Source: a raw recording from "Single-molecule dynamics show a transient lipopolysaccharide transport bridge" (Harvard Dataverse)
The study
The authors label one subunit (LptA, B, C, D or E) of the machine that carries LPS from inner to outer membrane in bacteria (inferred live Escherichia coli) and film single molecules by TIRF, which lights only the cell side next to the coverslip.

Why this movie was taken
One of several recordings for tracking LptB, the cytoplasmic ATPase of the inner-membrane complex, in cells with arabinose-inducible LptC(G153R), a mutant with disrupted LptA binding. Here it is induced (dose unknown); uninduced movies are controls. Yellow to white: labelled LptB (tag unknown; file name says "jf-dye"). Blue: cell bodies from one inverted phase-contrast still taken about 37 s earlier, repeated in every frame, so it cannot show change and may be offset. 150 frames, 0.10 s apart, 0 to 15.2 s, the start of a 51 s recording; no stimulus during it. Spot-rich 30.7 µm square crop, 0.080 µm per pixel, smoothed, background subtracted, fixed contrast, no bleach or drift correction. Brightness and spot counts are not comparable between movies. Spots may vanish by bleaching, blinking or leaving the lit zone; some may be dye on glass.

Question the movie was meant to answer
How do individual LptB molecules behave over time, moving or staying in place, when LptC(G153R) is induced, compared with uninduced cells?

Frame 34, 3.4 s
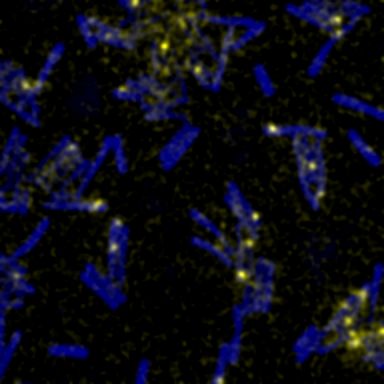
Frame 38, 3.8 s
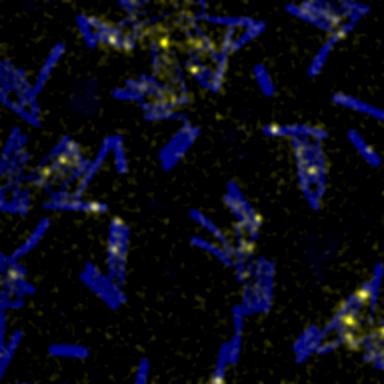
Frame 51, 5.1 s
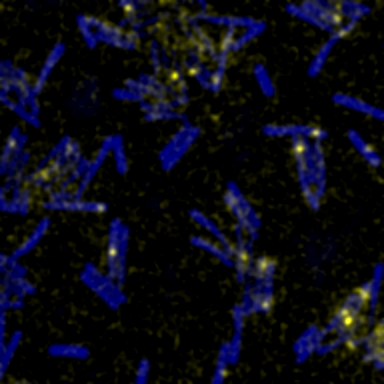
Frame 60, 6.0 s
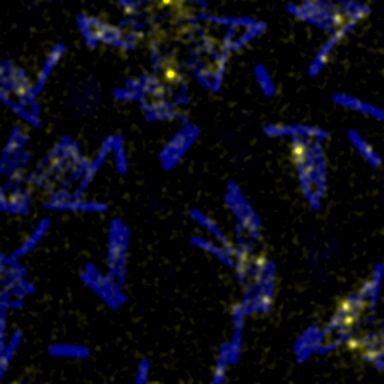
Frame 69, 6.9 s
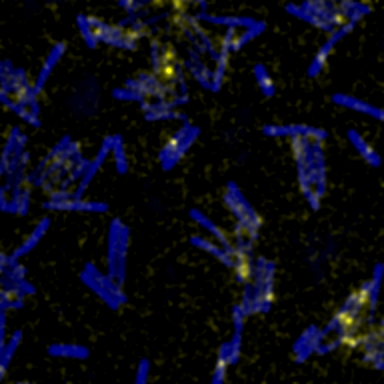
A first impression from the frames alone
A drifting LptB molecule stops at a site that LptB also occupies before and after. Seen: LptB sits near one site at about 3.4 to 4.7 s. A molecule then drifts about 0.8 µm from 7.6 to 8.1 s and holds to about 8.7 s at what looks like the same place (within roughly 0.3 µm by eye on the sheets). Signal is there again from about 9.3 to 11.2 s. The earlier notes recorded the drift and the pause, but not that the stopping point had been used before. Inference: reuse of one stopping point favours capture at a pre-existing place, such as a waiting LptA-LptD/E bridge end, over a random slow spell. Against this, the cluster is crowded, a blinking fixed molecule may have been there throughout, and a cell edge could stop a drifter at the same point.

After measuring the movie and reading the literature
Wandering transporter molecules, not a shared stopping point
A fluorescent transporter molecule in a bacterium slides quickly, slows, and overlaps a place where others had been, but this degree of overlap is common (44 of 99 neighbouring cases, controls included), so no docking site is needed to explain it.

LptB is the ATPase under the inner-membrane part of the LPS transport machine. If it docked on a waiting bridge end, it should stop, and others should stop at the same point. Two tests come first: no bridge component is imaged, so docking itself cannot be tested here, and the test of reuse that could be run did not support it.

What is seen is one event. A spot runs about 0.8 um in frames 76-80 and slows in 82-88, with LptB nearby in 25-47 and 91-112. The bouts are not at one point: relative to the hold, their parts average 0.14 to 0.46 um away, and only 6 of 23 earlier frames lie within 0.2 um. A truly fixed spot in the same movie returns eight times to within about 75 nm, so the method recognises a reused point.

Such overlap is ordinary. At least as much occurs in 8 of 17 neighbouring cases in this movie and 36 of 82 in the other five, including 9 of 18 in the uninduced controls. After a fast run, the next 7 frames landed on an earlier track in 1 of 17, a small sample. Pauses coincide with earlier pauses no more often than with other LptB positions nearby (9 of 94 against 12.5 expected; p 0.55-0.96 in the others).

Some measurements go against plain diffusion. Reuse exceeds a uniform-mask null in four of five other movies and nearly so here (p=0.065). The other-track null is conservative and missed real fixed spots. A single-D simulation yields so fast a run in only 0.5% of tracks, although 9 of 78 real tracks show one of 0.75 um or more. Bout 3 is in the 12th percentile of mobility at 0.2 s. Signal at the place is slightly raised in frames 89-90, which also fits one molecule dimming between bouts 2 and 3.

My explanation, inferred, is wandering within one small lit patch. Excerpting and processing could help create the impression: selected frames hide the movement between them, the smoothed and 2x enlarged display makes nearby spots look coincident, TIRF projects a curved surface to a plane, and only 15.2 of 51 s are available. Whole-field drift is too small (40 nm).

Confined diffusion of an E. coli inner-membrane protein is published (PMC5147803), and nothing new is left. The source paper could not be opened. The verdict covers this event; rare capture sites elsewhere are not excluded.

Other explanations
1. Capture at a pre-existing LptA-LptD/E bridge end. For: late bout 1, the hold and early bout 3 overlap within about 0.2 um; the run slows; bout 3 is rather slow at 0.2-0.4 s. Against: bout means differ by up to about 0.8 um; reuse does not exceed other-track positions; overlap is as common without induction (9/18); after fast runs it is seen in 1 of 17. LptA and LptD/E are not imaged, so the mechanism is untested. About 4%.
2. A cell edge or pole stops the molecule. For: the localisations fall off just above the site. Against: bout 3 continues about 0.55 um beyond the hold, to y about 33. As the specific stop about 25%; it is a version of the confinement reading, not exclusive of it.
3. One blinking fixed molecule throughout. Against: the place falls to its surroundings in frames 48-67 and 113-150, and positions drift, unlike the real fixed spot. For: signal stays somewhat raised in frames 89-90. Under 3%.
4. A linking error or two crossing molecules make the fast run. For: two spots lie in the column in frames 69-75. Against: from 75 to 84 one bright spot moves in steps under 5 px. About 10%; this would weaken the run but not the wandering.
5. Stage drift. Rejected: at most 40 nm whole-field shift; the fixed spot moves about 75 nm.

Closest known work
Nearest opened: PMC5147803 (Lill et al. 2016; passages read). Same: single-molecule tracking of an E. coli inner-membrane protein (TonB) showing confined lateral diffusion, radius about 0.27 um, further restricted when its outer-membrane partner has ligand. Differs: TonB/FepA, millisecond timing, no test of reused sites; its confinement is smaller than the patch here. Nothing is left as new.
PMC11898776 (mBio 2025; passages read). Same: asks where LPS transport occurs, and argues that OM docking points do not appear limited and that bridge formation is the control step. Differs: bulk labelling, no LptB tracks.
PMC10842706 (source): tried, could not be opened.
PMC13742822 and PMC12738788: opened with keyword searches; structural work, no passage on reuse of a place in cells.
PMC9972910, PMC8727689, PMC13056362, PMC8394669: not opened, search openings only; Lpt genetics, and methods for confinement or trapping.

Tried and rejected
COULD NOT BE RUN: LptD/E or LptA in a second channel; the full 51 s stack (only 15.2 s is available); shuffling within true single-cell outlines (the cluster is crowded and the phase still is 37 s old).
Gaussian fits of every maximum gave duplicates on saturated plateaus; replaced by refined centroids, links under 5 px per frame, one-frame gap.
Reuse test: pauses of at least 6 frames, radius of gyration under 95 nm; reuse if an earlier pause of another track, over 10 frames before, lay within 0.2 um. Main, mobile only: 9 of 94, against 12.5 for positions from other tracks within 1 um (p=0.92); five others p 0.55-0.96. Against a null uniform in the lit-cell mask: 5.0 (p=0.065), and significant excess in four of the five others, one of them uninduced (p=0.010). This counts for uneven positions; it cannot separate capture from uneven visibility.
By the strict 6-frame pause rule bout 1's pause (frames 27-34) is about 0.5 um from the hold, so the focal case itself is not a reuse.
Power: both nulls caught planted sites (18 pauses moved: 21 against 13.1 and 5.3). True fixed spots were caught only by the uniform null (15 against 7.2), not the other-track null (15 against 17.7), which is conservative because it draws from reused places themselves. Rare real sites could be missed.
Run-then-stop test: few runs (17 in six movies), and it takes the 7 frames right after the run, not the later 82-88 hold; weak test.

